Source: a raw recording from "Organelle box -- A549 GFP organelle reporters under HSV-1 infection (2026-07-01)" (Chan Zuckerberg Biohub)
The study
Live A549 human lung adenocarcinoma cells, each well carrying one GFP-tagged organelle marker, were left uninfected or infected with mCherry-tagged herpes simplex virus 1 at MOI 3. The collection images several organelle reporters with and without infection; nobody chose this field for what it shows, and it may be uneventful.

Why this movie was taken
It is one of 9 uninfected control fields from well A6, for comparison with 16 infected fields from well B6. Top left: GFP-CLTA, a marker for clathrin-coated vesicles (maximum projection, which may not span the cells' whole depth). Top right: label-free phase reconstructed from brightfield, one plane. Bottom left: the virus's mCherry channel, one plane; no virus was added here. Bottom right: Hoechst (DNA), one plane. Spinning-disk confocal, 0.351 µm per pixel. Seven frames, at 0, 3, 6, 9, 12, 15 and 18 h after virus was added to the infected wells; cells can move, divide or detach unseen between frames. Fluorescence is shown with gamma 0.7 and fixed contrast, and the brightest parts can saturate. No correction for bleaching, drift or focus. Fields of one well may overlap and are not independent replicates.

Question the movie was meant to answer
Without infection, do the clathrin reporter, cell shape and cover, and nuclei change over 18 h, and if so how?

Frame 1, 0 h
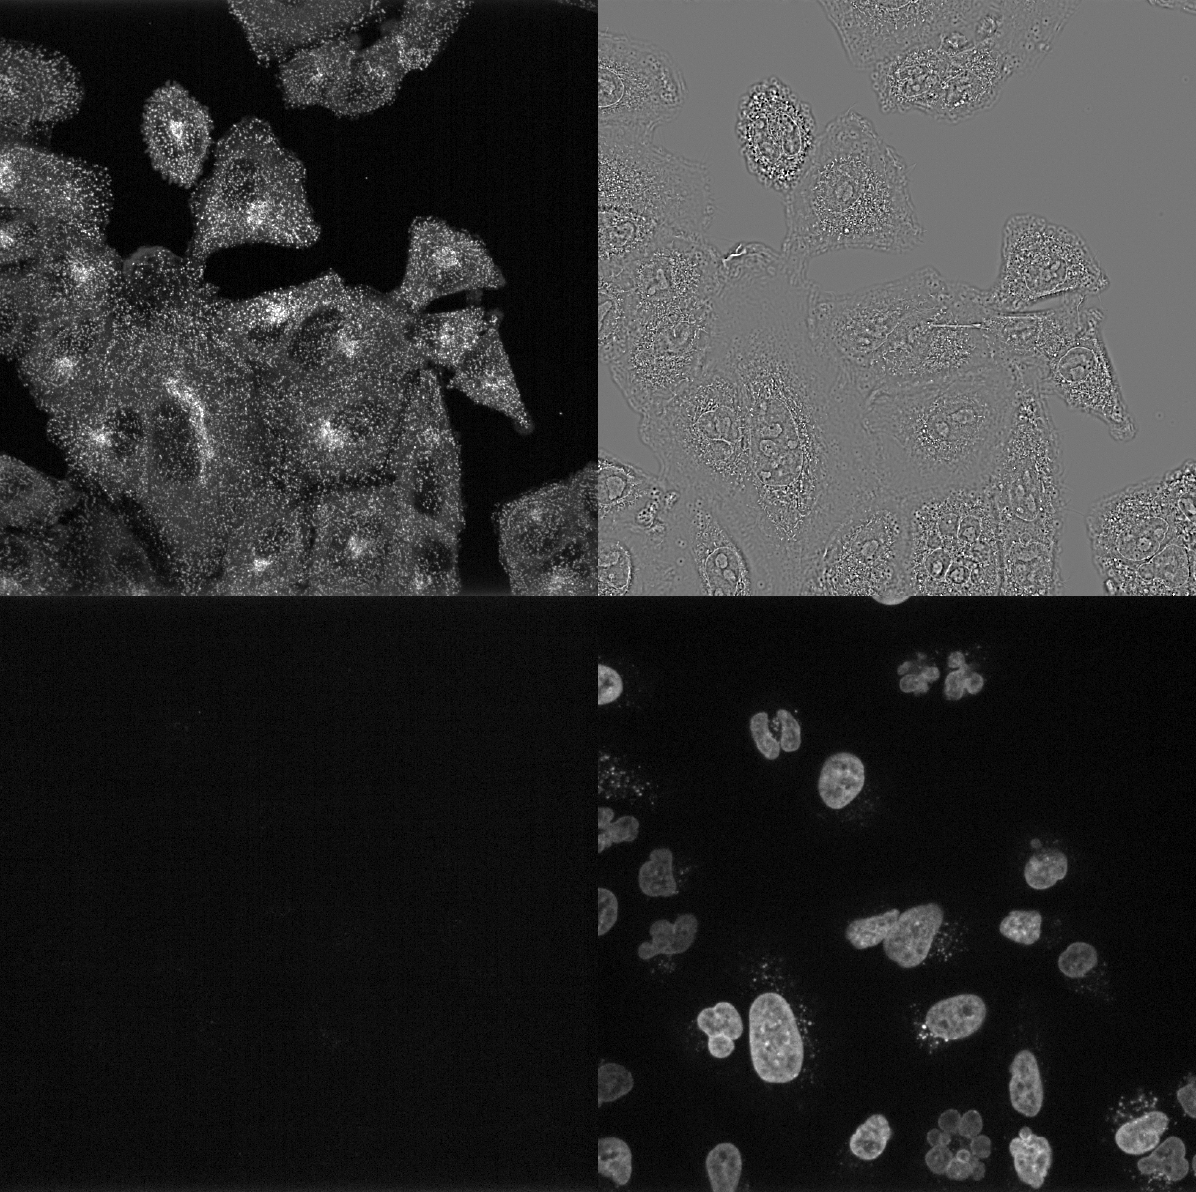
Clathrin coats are sorting vesicle cargo throughout these uninfected A549 cells. Light chain A (CLTA) binds heavy chain in three-legged triskelia, which assemble into cages. From other work, AP-2 recruits them to the plasma membrane for endocytosis, while AP-1 and GGA adaptors recruit them to the trans-Golgi network and endosomes. Canonical pits live about a minute and flat plaques several minutes (PMC2731173), so 3 h sampling reports their steady-state distribution, not single events.

Both pools appear present: GFP-CLTA puncta are scattered to the cell margins, and most cells also have a dense juxtanuclear cluster, probably Golgi and recycling endosomes. In the largest cell this cluster stretches into a ribbon along its big oval nucleus. The diffuse signal is probably unassembled clathrin plus out-of-focus coats.

The cells are flat and spread, forming a patchy epithelial sheet that covers about two-thirds of the field, with free edges into which they could migrate or divide. Nuclei are strikingly uneven before any treatment effect: many are oval, but others are lobed, paired or a rosette of small bodies. These could reflect earlier faulty mitoses or, where two lobed nuclei lie side by side, daughters still rebuilding their nuclei after division. Cytoplasmic Hoechst specks may be dye in lysosomes. No clear mitotic figure is visible, and mCherry is essentially blank, as expected without virus. This is the baseline against which infection-driven changes in trafficking, shape and nuclei must be judged.

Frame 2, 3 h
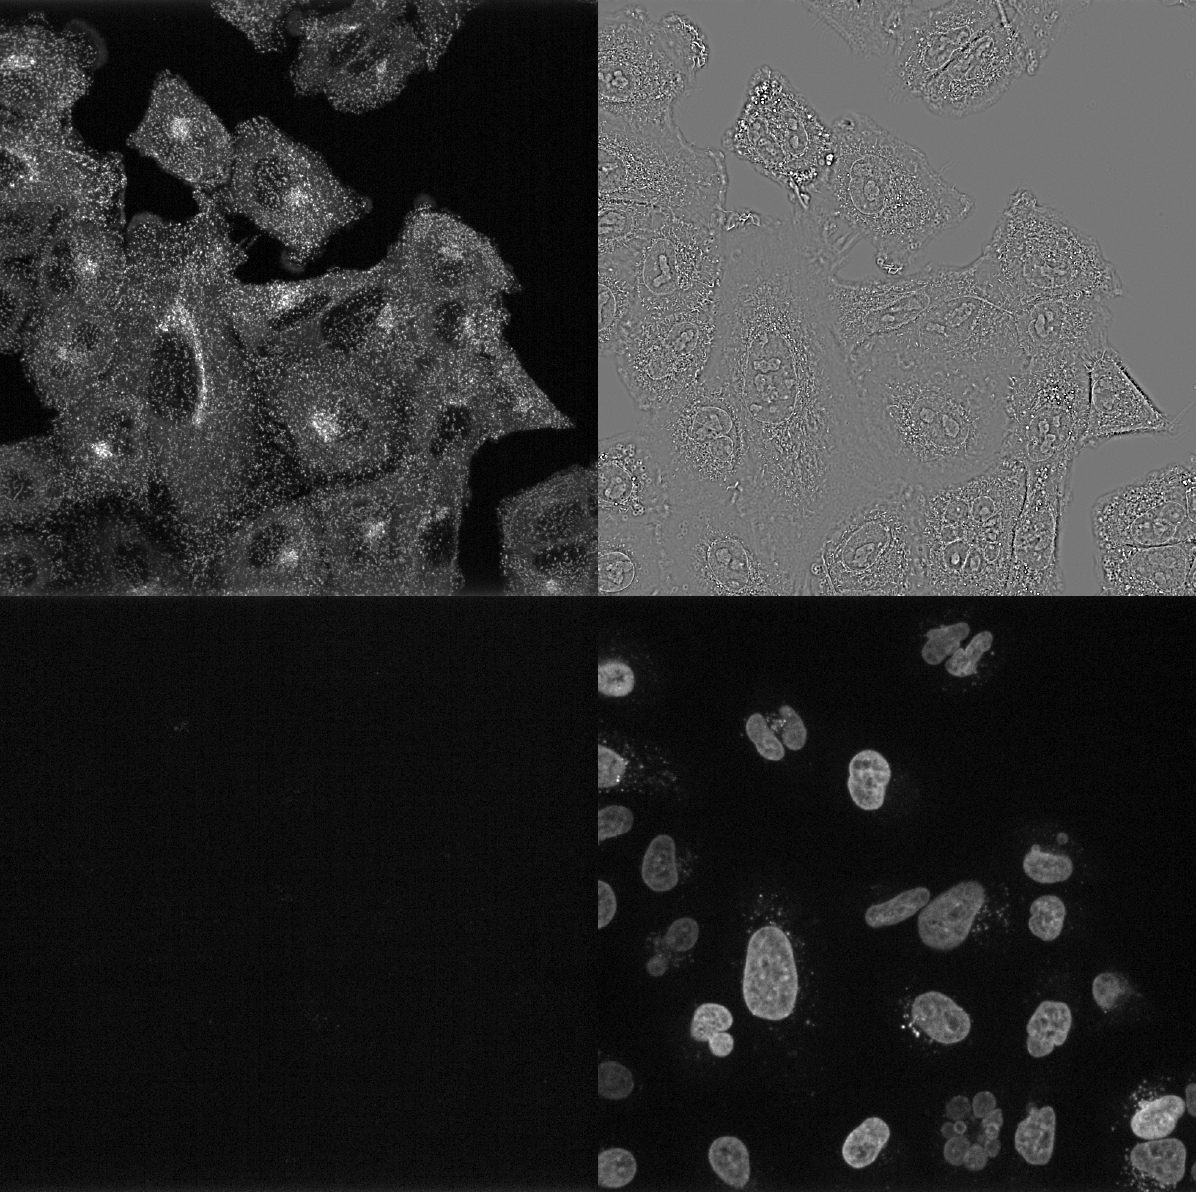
These uninfected cells are reshaping and migrating while their clathrin system keeps its layout. GFP-CLTA still fills peripheral puncta and juxtanuclear clusters, and the largest cell's ribbon has travelled with its nucleus, as expected if these coats sit on Golgi or endosomal membranes held near it. The compact, granular cell at the free edge has spread into a flatter polygon, and cells on the opposite side have closed most of the cleft separating them, probably by lamellipodial spreading and new cell-cell contacts.

Several nuclei have become smoother. The two lobed clusters near the top are now a pair of elongated nuclei with a sharp boundary between their cells, so they were probably daughters in early G1, their nuclei expanding and rounding up after division. Not every irregular nucleus resolves this way: the rosette, a bilobed nucleus and a micronucleus-like body persist. Single-plane Hoechst could also hide connections between lobes. No mitotic figure is visible.

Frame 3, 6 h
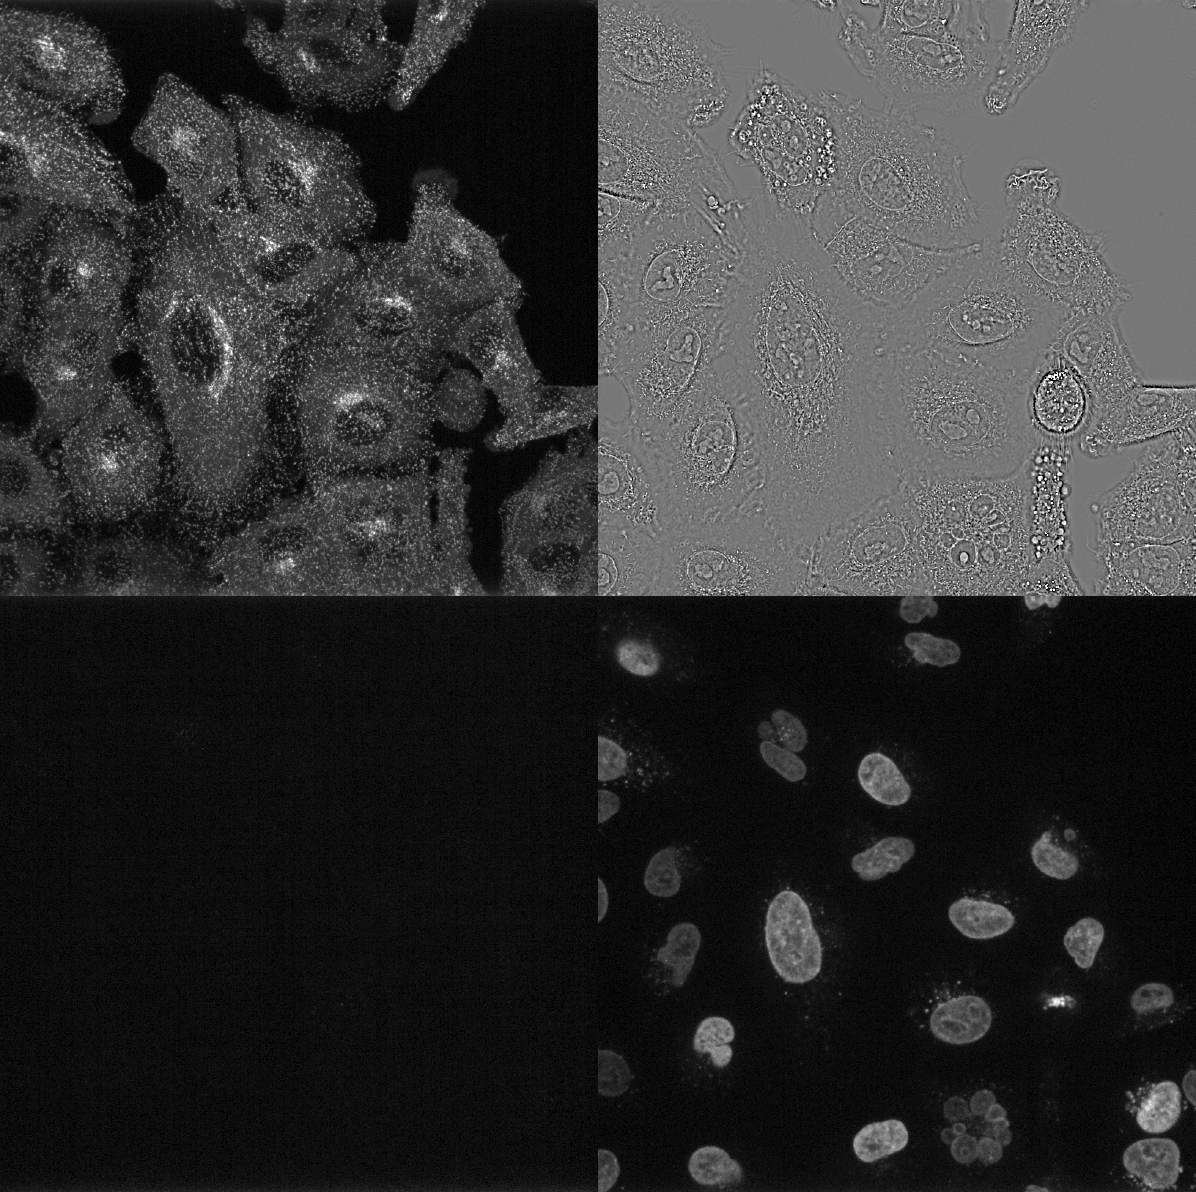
One A549 cell has entered mitosis, the first clear division figure in this uninfected field. The cell near the sheet's free edge, whose nucleus was lobed at 3 h, has rounded up, and its chromatin now forms a short, bright bar, most likely a metaphase plate seen side-on, though dying-cell condensation cannot be fully excluded. Its GFP-CLTA is somewhat dimmer than its neighbours' and has no juxtanuclear cluster, but fine puncta are still scattered through the cell over a diffuse haze. That fits the Golgi dispersal known in mitosis with coats still present elsewhere, although the projection may miss part of a tall cell.

Interphase cells keep their puncta and clusters while the sheet rearranges. One cell has moved up to close the gap below its neighbours, and the two adjacent nuclei at mid-sheet have separated. Another cell has withdrawn toward the lower border, leaving a narrow, granular strip, probably its retracting rear. The largest cell's ribbon now flanks both sides of its nucleus, one arm much stronger. The rosette and a paired nucleus have kept their form for 6 h, too short to say whether these cells can still divide. mCherry stays blank.

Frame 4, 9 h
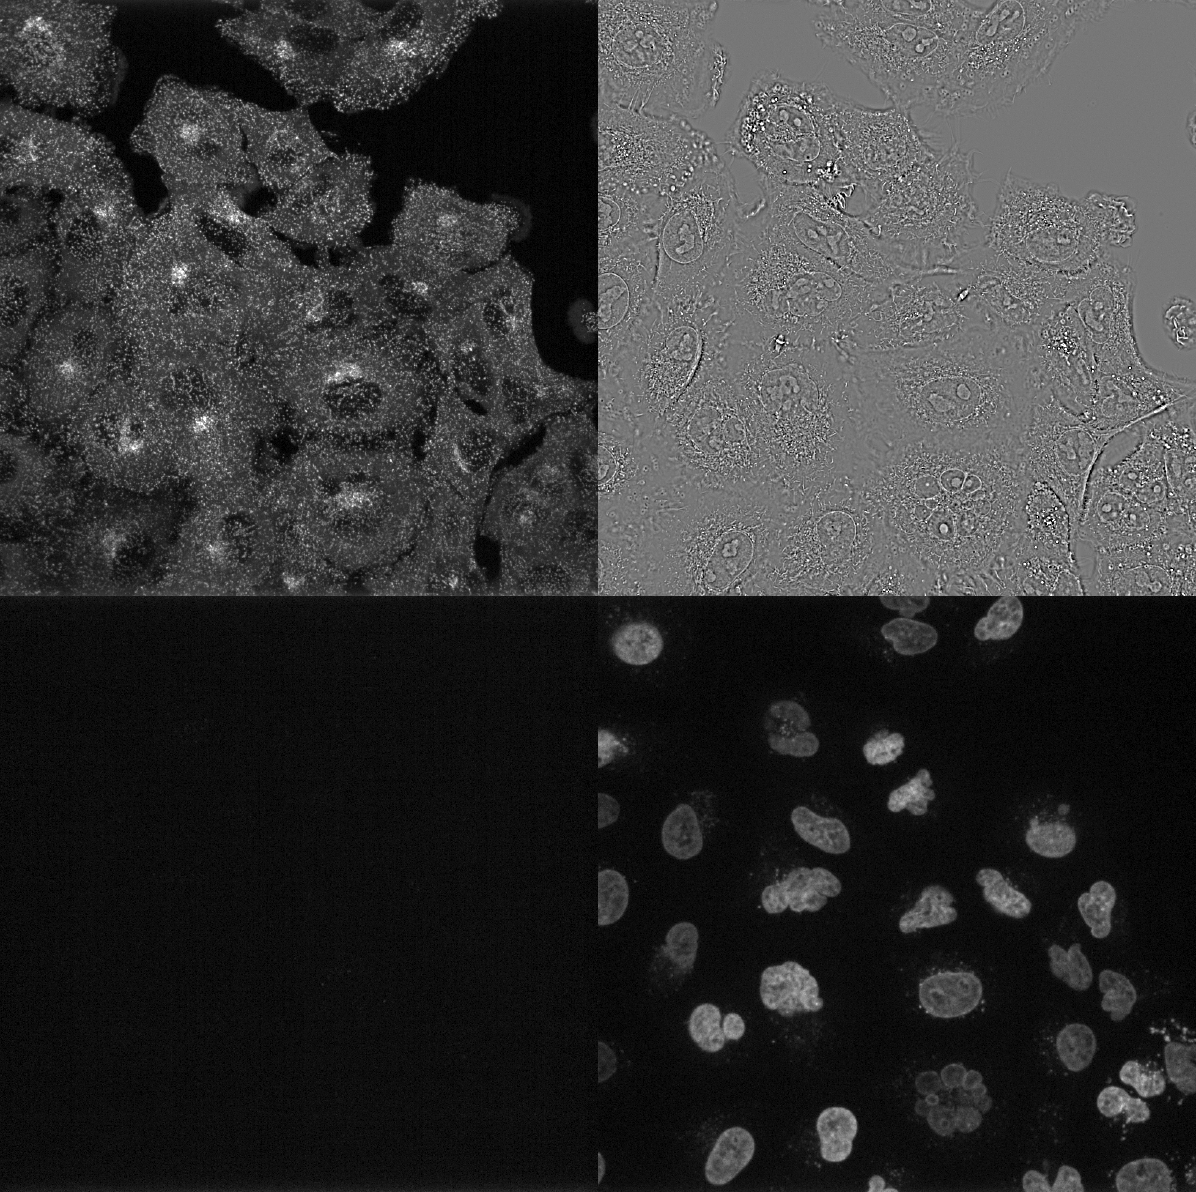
A burst of divisions has swept through this uninfected sheet. At least four large nuclei have each been replaced by two smaller, crumpled or notched ones, including that of the largest cell and a bright nucleus near the lower corner, whose two successors are equal and each carry about half its Hoechst. The 6 h mitotic cell has given way to two flat neighbours with notched nuclei. That outcome supports metaphase over dying-cell condensation. Anaphase and cytokinesis fell between frames, so parentage is inferred from position. Small dense spots between two of the pairs may be midbodies.

The crumpled nuclei fit early G1, when the envelope has re-formed around incompletely expanded chromatin, as inferred at 3 h. The largest cell's clathrin ribbon is now one compact cluster in each daughter, consistent with Golgi and endosomal membranes being partitioned and regathered near the centrosome. Peripheral puncta persist, so the daughters are again building coats.

The rosette and the unequal bilobed nucleus persist and have not divided so far. New cells and spreading have filled much of the gap near the free edge, while mCherry stays blank.

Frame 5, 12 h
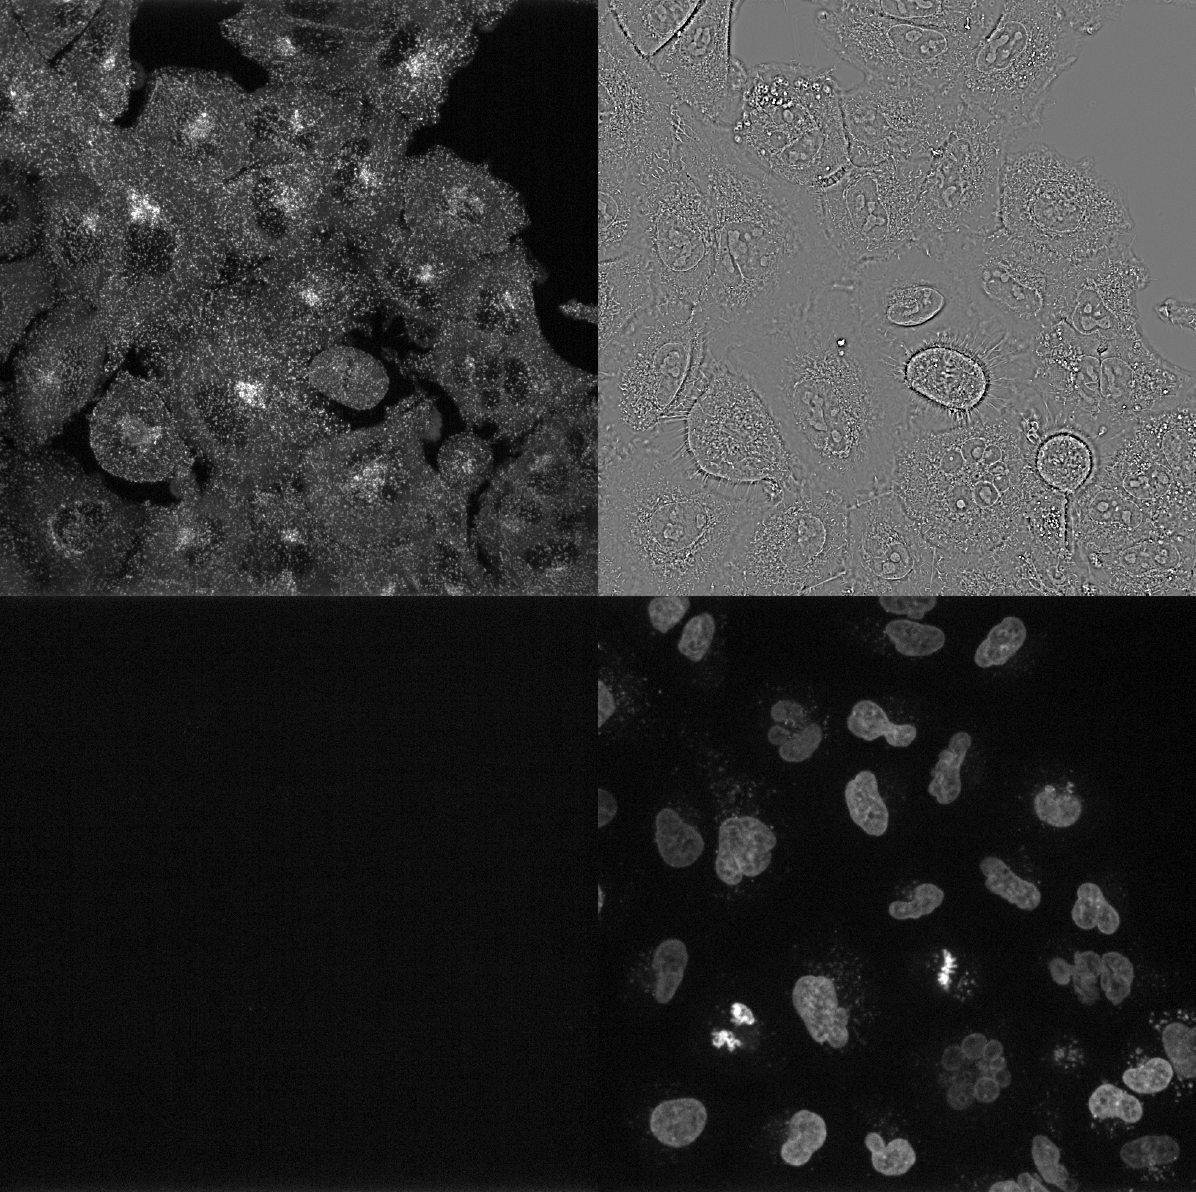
The sheet keeps cycling: at least two more cells are now in mitosis. The cell with the large mid-sheet oval nucleus has rounded up on radiating retraction fibres, its chromosomes in a ragged metaphase plate. Its GFP-CLTA shows no juxtanuclear cluster, as in the 6 h mitosis, but it is bright and full of fine puncta, so mitosis need not dim the reporter.

The unequal bilobed nucleus has become two condensed, irregular masses about 10 µm apart, probably anaphase or early telophase, so its odd shape did not bar the cell from mitosis. Its clathrin concentrates in a lens about 15 µm long lying between and across the two masses, with brighter spots at both ends. This may be spindle-bound clathrin, which crosslinks kinetochore fibres (PMC3702553), or regathering Golgi coats; no furrow is visible, so an earlier stage with chromosomes flanking a spindle is also possible. A third cell has balled up on a thin tail with only Hoechst specks visible; its chromatin may lie above the focal plane, leaving mitosis or detachment open.

The largest cell's daughters have moved farther apart, from about 35 to 63 µm between nuclei, each keeping a cluster beside its expanding but still lobed nucleus. Two nuclei replace one at the upper corner, probably another division. Spreading has nearly closed the upper cleft; the rosette persists, and mCherry stays blank.

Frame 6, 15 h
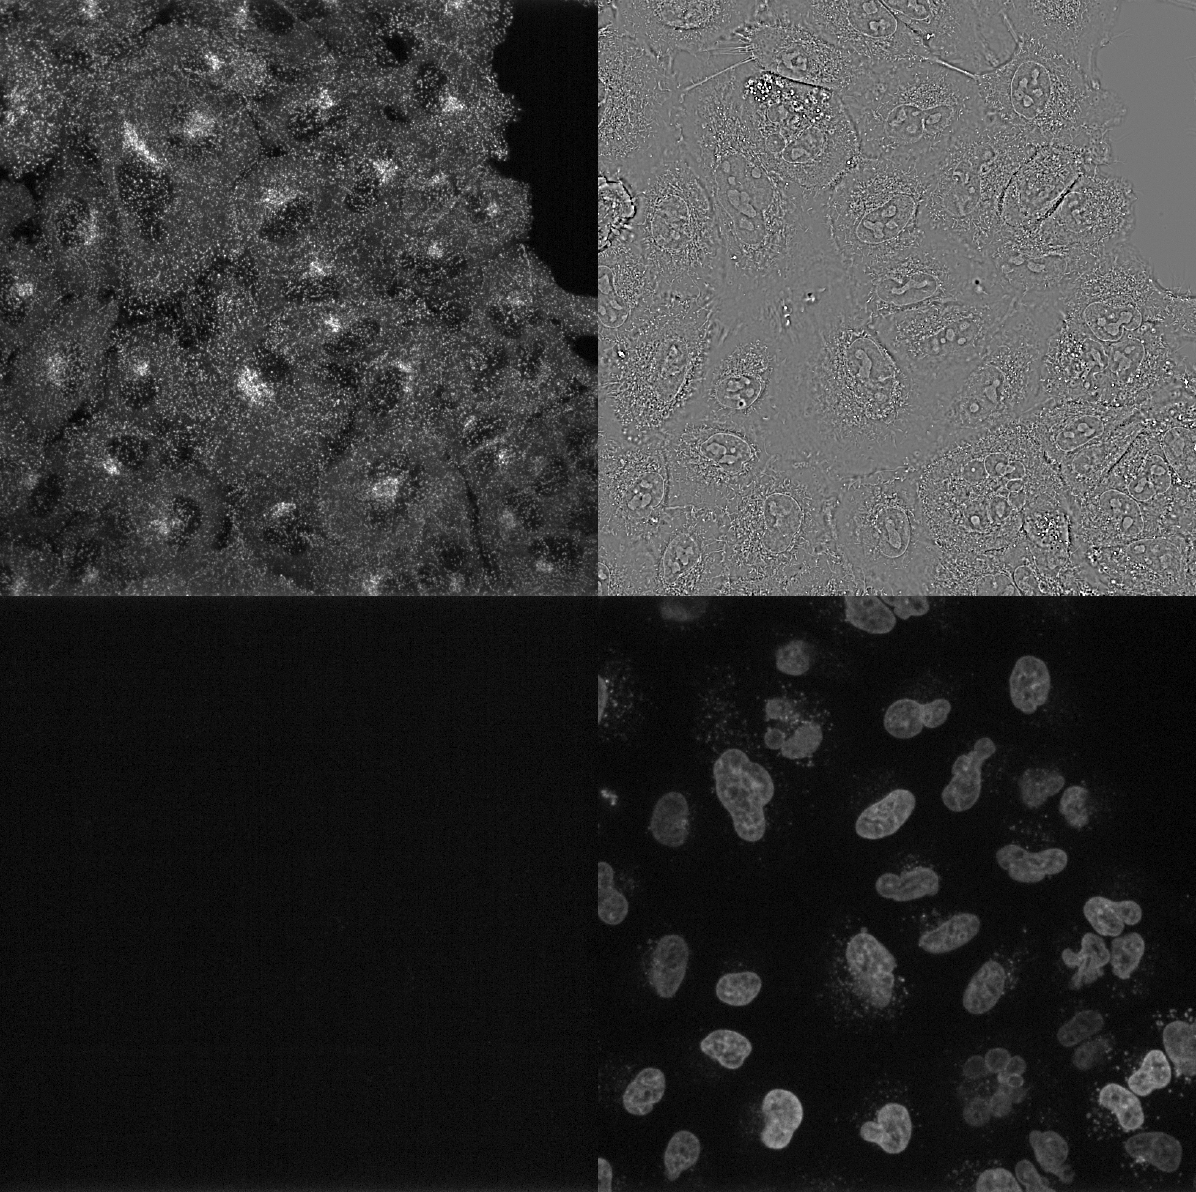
All three cells that had rounded up by 12 h now appear to have divided, and their daughters have flattened back into the sheet. The metaphase cell and the anaphase/telophase cell have each given two compact interphase nuclei about 22 µm apart. Two dim neighbouring nuclei lie where the balled cell with a tail was, so it was most likely in mitosis rather than detaching. The cell nearest the free edge also seems to have divided unseen: two small nuclei replace one, with a sharp new boundary between them.

In the first two pairs, each daughter now has its own juxtanuclear GFP-CLTA cluster plus scattered puncta. This suggests that the loss of the cluster in the metaphase cell was reversible, with Golgi and endosomal membranes regathering around the centrosome. In one daughter of the original largest cell, the compact cluster has stretched back into a ribbon as its nucleus elongated.

Cells have filled the upper gap and advanced the free edge. At the opposite border a granular cell has rounded up, and the flat nucleus seen there at 12 h is now a small clump of condensed chromatin. It is probably in mitosis, though the border cuts it off and death is not excluded. The rosette persists, and mCherry stays blank.

